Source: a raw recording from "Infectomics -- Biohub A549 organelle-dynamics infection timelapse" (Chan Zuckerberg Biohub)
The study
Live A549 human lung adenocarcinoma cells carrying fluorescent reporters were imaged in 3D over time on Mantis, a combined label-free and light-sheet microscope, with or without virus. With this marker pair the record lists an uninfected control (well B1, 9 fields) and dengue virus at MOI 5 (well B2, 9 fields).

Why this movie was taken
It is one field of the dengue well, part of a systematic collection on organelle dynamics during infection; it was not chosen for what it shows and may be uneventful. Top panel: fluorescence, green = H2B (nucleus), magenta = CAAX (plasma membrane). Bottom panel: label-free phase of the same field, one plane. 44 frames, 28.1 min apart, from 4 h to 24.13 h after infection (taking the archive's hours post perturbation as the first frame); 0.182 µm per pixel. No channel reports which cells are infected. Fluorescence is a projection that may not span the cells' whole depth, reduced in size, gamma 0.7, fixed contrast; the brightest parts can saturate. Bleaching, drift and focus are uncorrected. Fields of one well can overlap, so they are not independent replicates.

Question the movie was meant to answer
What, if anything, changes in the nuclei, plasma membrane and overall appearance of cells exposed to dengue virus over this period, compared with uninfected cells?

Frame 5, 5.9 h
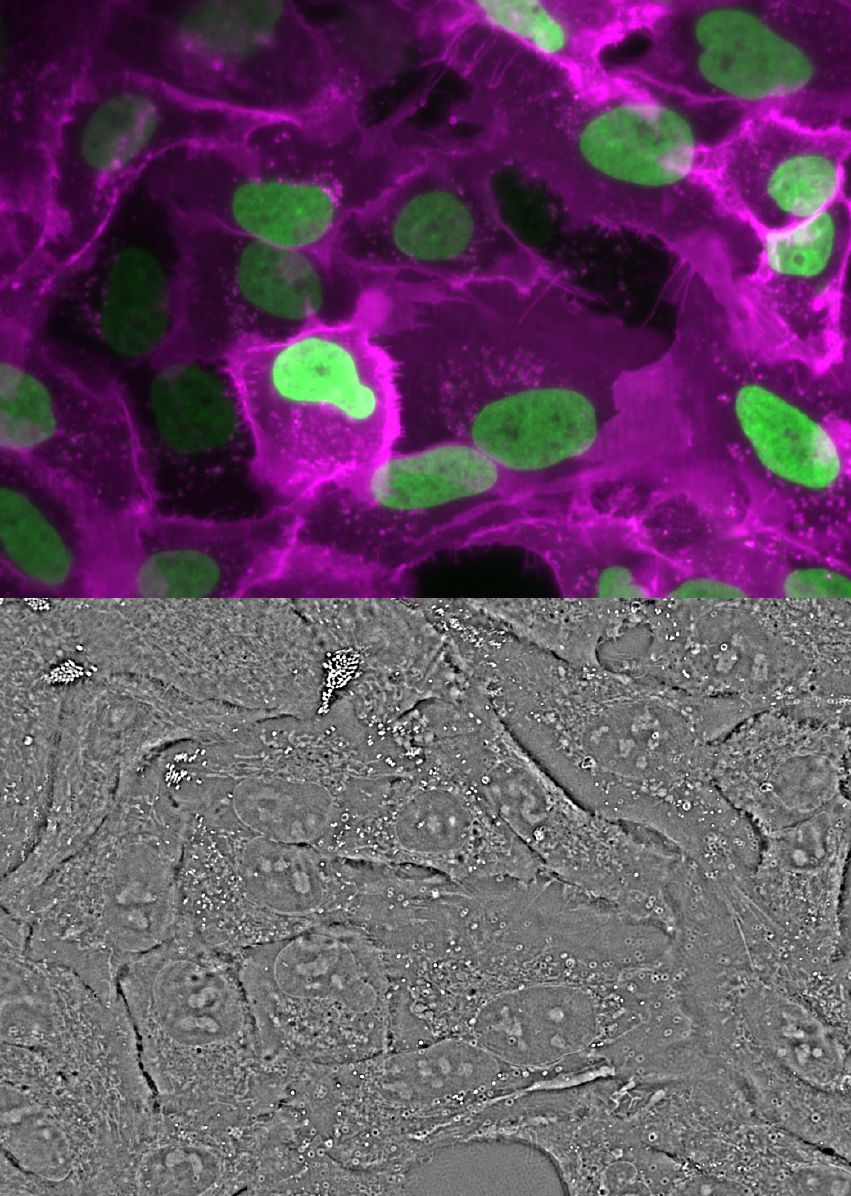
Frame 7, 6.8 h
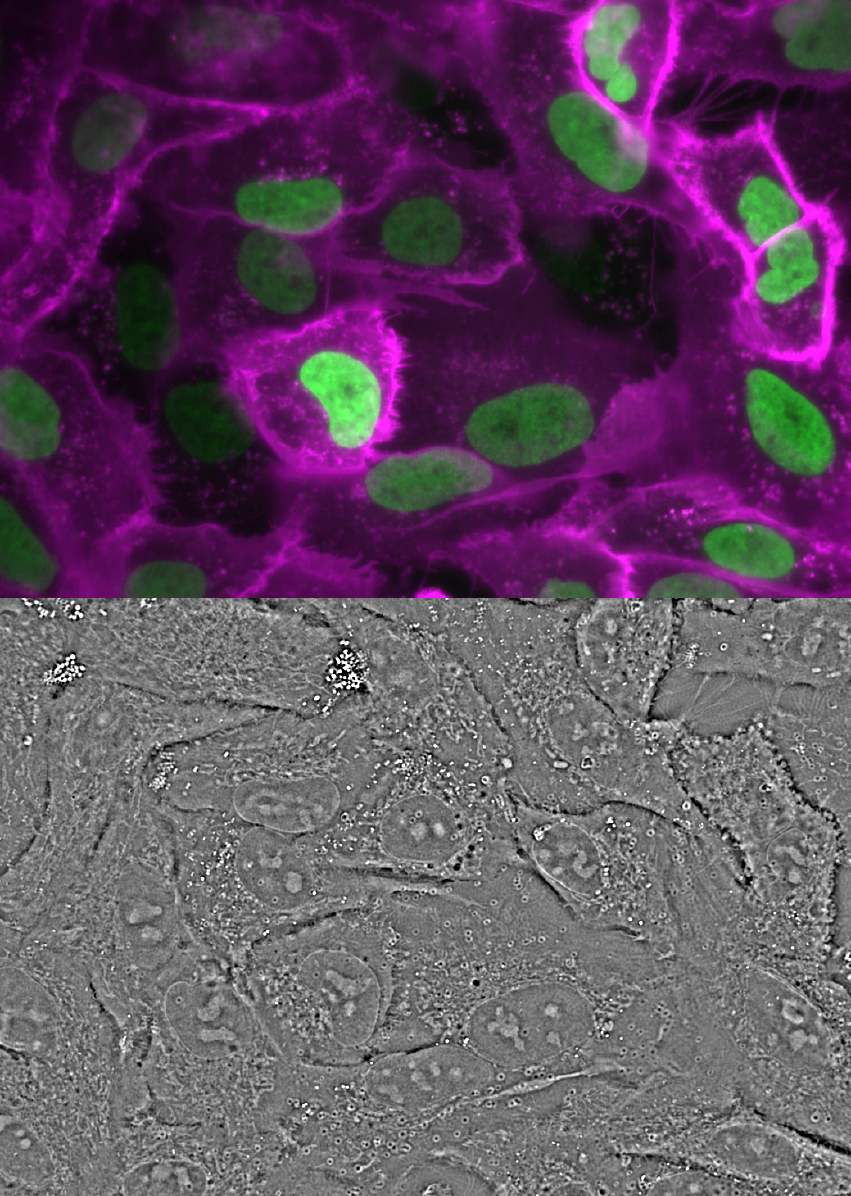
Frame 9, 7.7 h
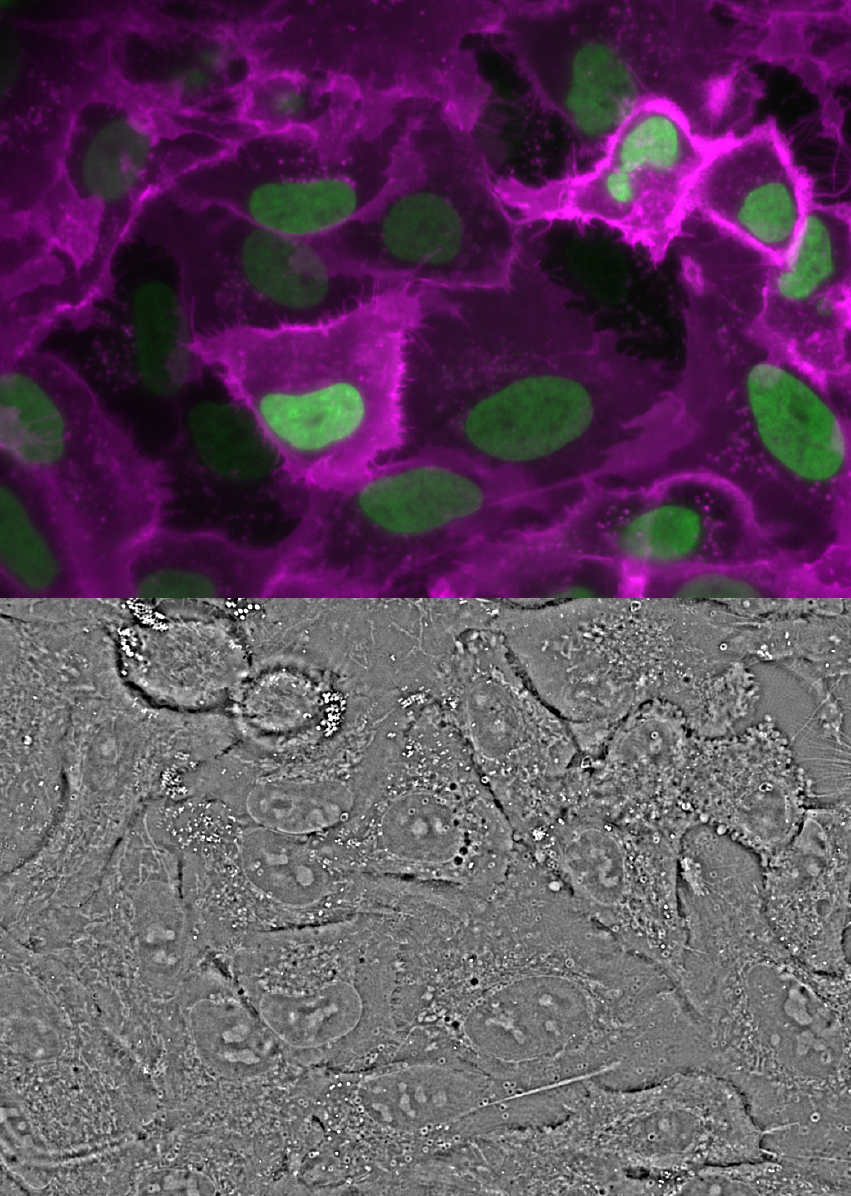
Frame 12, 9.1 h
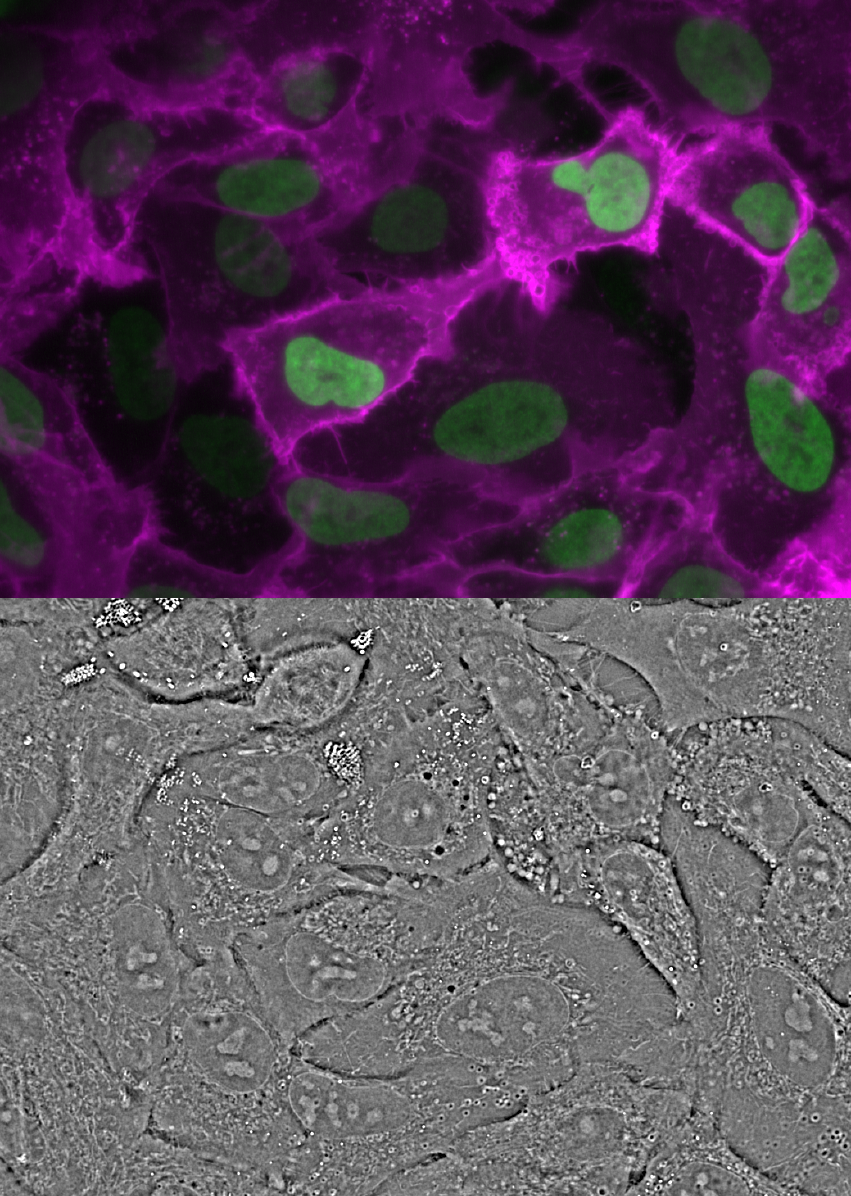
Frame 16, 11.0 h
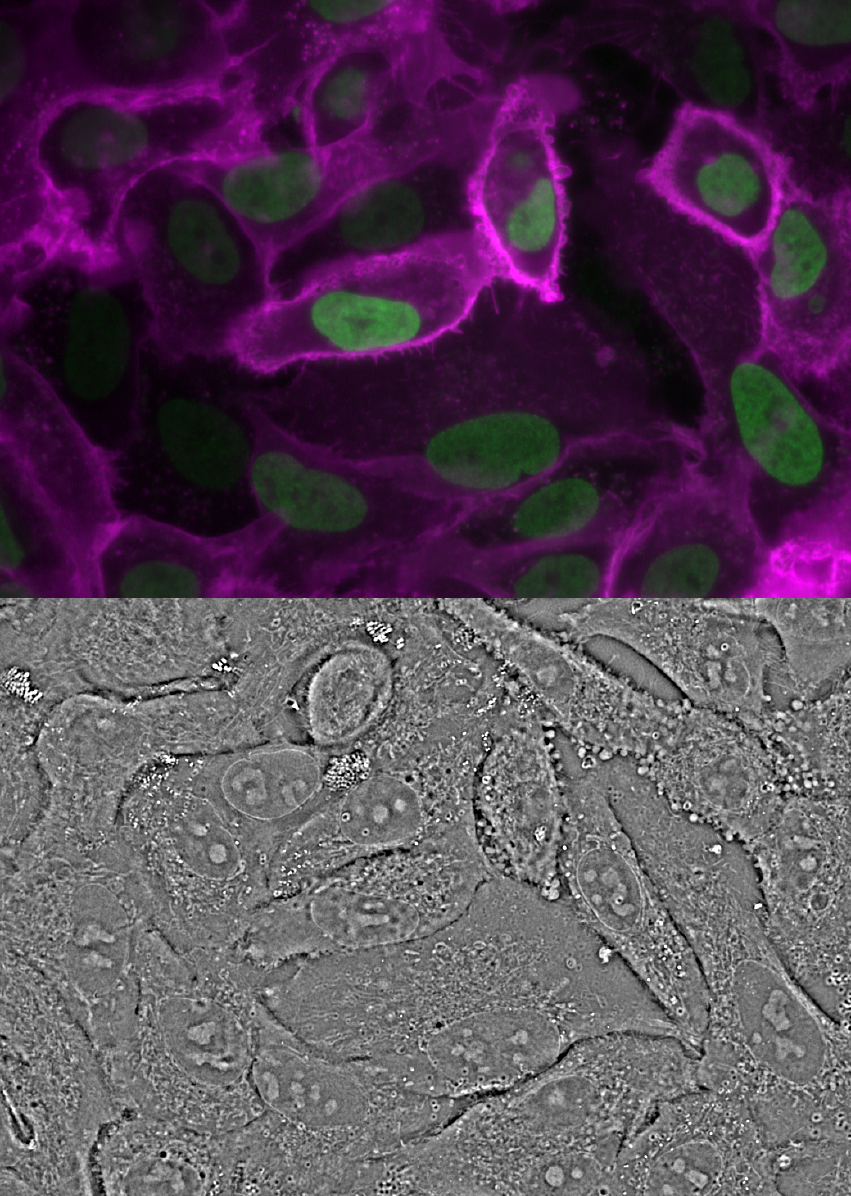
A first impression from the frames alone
A probable micronucleus compacts, reopens and meets the nucleus before its cell declines, while the sister stays intact. Seen: a faint round H2B body beside the nucleus (from 5.9 h) becomes small and bright by 15.7-18.5 h. It reaches the nuclear edge at 19.4 h, looks looser or ring-like, and is then lost as the nucleus shrinks to 24.1 h. The sister nucleus under the same light keeps its size. Established: micronuclei often rupture irreversibly. Inference: rupture may compact the chromatin, and later contact with the nucleus may be refusion or simple crowding. Whether it contributes to the cell's decline is unknown. The late contact is the part ordinary rupture does not explain.

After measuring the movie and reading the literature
Satellite nucleus condenses, then loosens as cell shrinks
In one dengue-exposed cell, a small satellite nucleus stayed visible for about nine hours, condensed over about two hours into a bright speck touching the main nucleus, and then loosened, ring-like in two frames, as the main nucleus began its largest shrinkage.

One body in one cell, 1 of 6 movies, behaves as described here; nothing is claimed for other cells or for dengue. The deciding tests, an import or lamin reporter and the raw z-stack, could not be run.

The lower cell of a right-hand pair carries a small H2B-positive body from 5.9 h. It lies inside one CAAX outline, without a magenta counterpart, and is a dark phase disc in all of frames 9-25 though not in 7-8. Micronucleus is the natural reading.

The phase disc disappears between 15.2 and 15.7 h. The H2B changes more slowly: its diameter is about 3.1 µm until 12.9 h, already 2.2 µm just before the phase disc is lost, and about 1.6 µm by 17.1 h, while its peak rises from 0.43 to about 2.5-3 times the sister nucleus's mean. I infer envelope rupture with chromatin condensation. Against this, integrated H2B falls before the event and then triples, and the same cell's main nucleus brightens by about 18% relative to the sister. Phase is one plane and the fluorescence is a projection of limited depth, so vertical movement may contribute. It would not readily make the body smaller and irregular, and bleaching would dim rather than brighten it.

The speck reaches the nuclear edge by about 19 h, before the nucleus takes its largest step down in area, 17% between 19.5 and 19.9 h. It then loosens. A hollow centre is clear in only two frames, 20.4-20.9 h, and shallow or absent in the others. The site is darker in phase at 20.4-23.2 h, but without a rim, close to the nucleus and in brightening cytoplasm. General degeneration loosening the chromatin is the simplest reading; re-enclosure, fusion, or a bleb of the main nucleus are not excluded. The nucleus had been shrinking slowly since about 11 h, before the condensation, so the sequence does not make the body the cause of decline. The sister nucleus grew and then stayed large.

No second case was found in two dengue and three uninfected movies, but the detector loses this body at contact and would miss dim ones.

The record has no paper. Irreversible micronuclear rupture and more frequent death of micronucleated cells are established. What remains is a single late loosening beside the nucleus that I did not meet in the passages read.

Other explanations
(1) Movement in depth. Contributory about 0.35, sole cause about 0.1. For: non-conserved H2B, the main nucleus brightening relative to the sister, single-plane phase. Against: smaller, irregular shape.
(2) Re-enclosure or fusion with the nucleus. About 0.15. For: close contact from frame 33, darker phase later. Against: no rim in phase, no measured H2B transfer, shallow or no ring in most frames.
(3) Ring is a bleb of the main nucleus. About 0.15. For: granular edge at the same pole from frame 35. Against: position continuous over frames 33-36, at 28-min sampling.
(4) Vesicle, debris or another cell's fragment. Under 0.03. Against: H2B without CAAX, inside one cell, disc in phase.
(5) Bleaching or display artefact. Under 0.03: the sister under the same light does not show it.
(6) Condensation harmed the cell, shared prior stress, or dengue: untested. The nucleus was already shrinking slowly before condensation, which favours shared stress over the body as cause.

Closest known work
NEAREST: PMC8080619 (opened, passages), a review: micronuclear envelopes rupture frequently and irreversibly, citing Hatch 2013. Same: interphase rupture. Left as new: only the late loosening beside the nucleus, in one cell; I read selected passages, so its absence from print is not established.
PMC6465242 (opened, passages): collapsed micronuclei with ER membrane in the core, and reincorporation into the primary nucleus. Differs: no such time course in what I read.
PMC11445188 (opened, passages): laser-induced rupture, 'generally irreversible'. Differs: induced, first minutes.
PMC7502055 and PMC9968706 (opened, passages): HeLa H2B-GFP; most micronuclei persist, about 10-24% reincorporate, death is more frequent in micronucleated cells. Differs: no phase timing or interphase ring in what I read.
PMC9894866 (opened, passages): live NLS loss and cGAS. PMC8605325, PMC10837050 (opened; keyword passages gave nothing on compaction). PMC5180086 (abstract only): Zika causes mitotic abnormalities.

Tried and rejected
A check gave no output and was replaced by a check. A check followed the wrong sister and lost the body at frames 32-33; replaced by checks. Lower-nucleus segmentation fails at frames 42-44 in a check. My earlier wording was narrowed on re-reading: only the phase change is abrupt, contact is not explained by shrinkage, decline did not start with the loosening, and the sister grows. A maximum projection (type not stated) predicts about 1.9-fold from frame 20 and matches that comparison, but predicts only 1.3-fold from frame 25 where 3.3-fold is measured; it is not a sufficient explanation.

